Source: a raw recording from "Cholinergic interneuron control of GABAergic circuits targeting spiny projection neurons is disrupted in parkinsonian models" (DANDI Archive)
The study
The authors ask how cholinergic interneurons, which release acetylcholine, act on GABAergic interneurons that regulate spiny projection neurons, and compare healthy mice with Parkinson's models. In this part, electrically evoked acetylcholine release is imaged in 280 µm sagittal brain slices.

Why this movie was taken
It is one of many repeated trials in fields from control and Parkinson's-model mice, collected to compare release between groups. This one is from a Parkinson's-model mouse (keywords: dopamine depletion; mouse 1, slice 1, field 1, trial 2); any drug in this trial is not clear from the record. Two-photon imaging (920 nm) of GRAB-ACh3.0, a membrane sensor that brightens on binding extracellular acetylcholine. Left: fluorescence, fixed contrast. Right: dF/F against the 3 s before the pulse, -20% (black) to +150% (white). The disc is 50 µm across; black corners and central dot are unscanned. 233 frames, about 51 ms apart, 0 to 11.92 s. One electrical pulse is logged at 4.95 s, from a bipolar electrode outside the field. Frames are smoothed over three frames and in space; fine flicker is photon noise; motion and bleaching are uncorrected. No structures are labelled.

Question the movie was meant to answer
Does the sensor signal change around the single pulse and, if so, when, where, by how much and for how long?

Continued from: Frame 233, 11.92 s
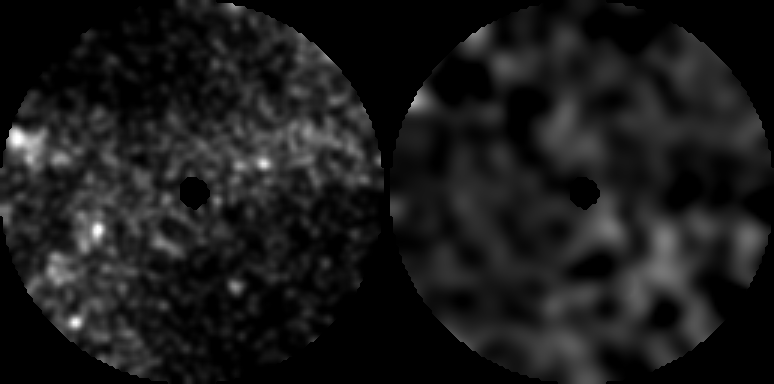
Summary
Striatal cholinergic interneurons release acetylcholine from dense axonal arbors, and acetylcholinesterase and diffusion then remove it. GRAB-ACh3.0 on nearby membranes brightens while transmitter is bound. Before the pulse the dopamine-depleted slice was quiet except for one small, local rise at about 1.28-1.44 s, roughly 25-30% over 12-16 µm of the neuropil band, probably spontaneous release; steady tonic release would be hidden in the baseline. A faint rise at 4.88 s was probably evoked signal carried backward by smoothing. At 4.93-5.04 s the sensor-bearing neuropil brightened together, the band averaging about 110% dF/F, probably because the pulse fired many cholinergic axons almost synchronously. Hot spots grew in place; the apparent spread toward the field's rim is best explained by scan order. The signal then fell with a time constant of about 0.3 s, the band reaching about 45% at 5.29 s, 10% at 5.75 s and baseline by about 6.0 s. Sensor unbinding may have stretched this decay. The neuropil then stayed at rest until 11.92 s, with no further transient and no undershoot distinguishable from slow bleaching.

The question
Yes: the sensor signal changed once around the pulse. It began within the frame spanning the logged pulse (4.93 s), was strongest at 4.98-5.04 s, had halved by 5.29 s and was at baseline about 1 s after the pulse. The rise covered most sensor-bearing tissue, averaging about 80% over the field, 110% in the neuropil band and 70% around the puncta. The movie answers this well for occurrence, average size and duration, but only partly for onset and place: smoothing and scan order blur onset by about a frame, the display ceiling hides only the hottest spots, and sensor-poor tissue is unreadable. One control field imaged the same way peaked near 65% with a time constant of about 0.2 s, but model fields themselves ranged from about 50 to 80% and 0.2 to 0.3 s. One trial, with drug condition unclear, therefore cannot show whether Parkinson's-model release is abnormal.

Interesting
1. The response was uneven: the band rose earlier and further than other sensor-bearing neuropil, then kept a roughly 1.4-fold lead throughout the decay. Denser release sites in the band, with acetylcholine reaching or binding more slowly elsewhere, could explain this, as could uneven expression or background light. Confidence is moderate that it is real, low on cause. Averaging repeated trials, labelling cholinergic axons and calibrating the sensor with saturating acetylcholine would test this.

2. The bright edge patch, about 5 by 7 µm, barely responded while neuropil around it roughly doubled. It may hold internal sensor or autofluorescence, perhaps in part of a cell. I am fairly sure it responded weakly, but unsure of its identity. Saturating agonist, a cell marker and spectral imaging would help.

3. The small local rise at about 1.3 s lasted only some 0.2 s and reached about a quarter of the evoked peak in the same neuropil. Spontaneous firing of one or a few cholinergic axons is likely, since activating a single interneuron in a slice releases detectable acetylcholine (PMC10611775), and similar brief events appear in other fields, control included. Confidence is moderate. Recording interneurons during imaging, blocking action potentials, and a muscarinic antagonist that blocks the sensor would test it.

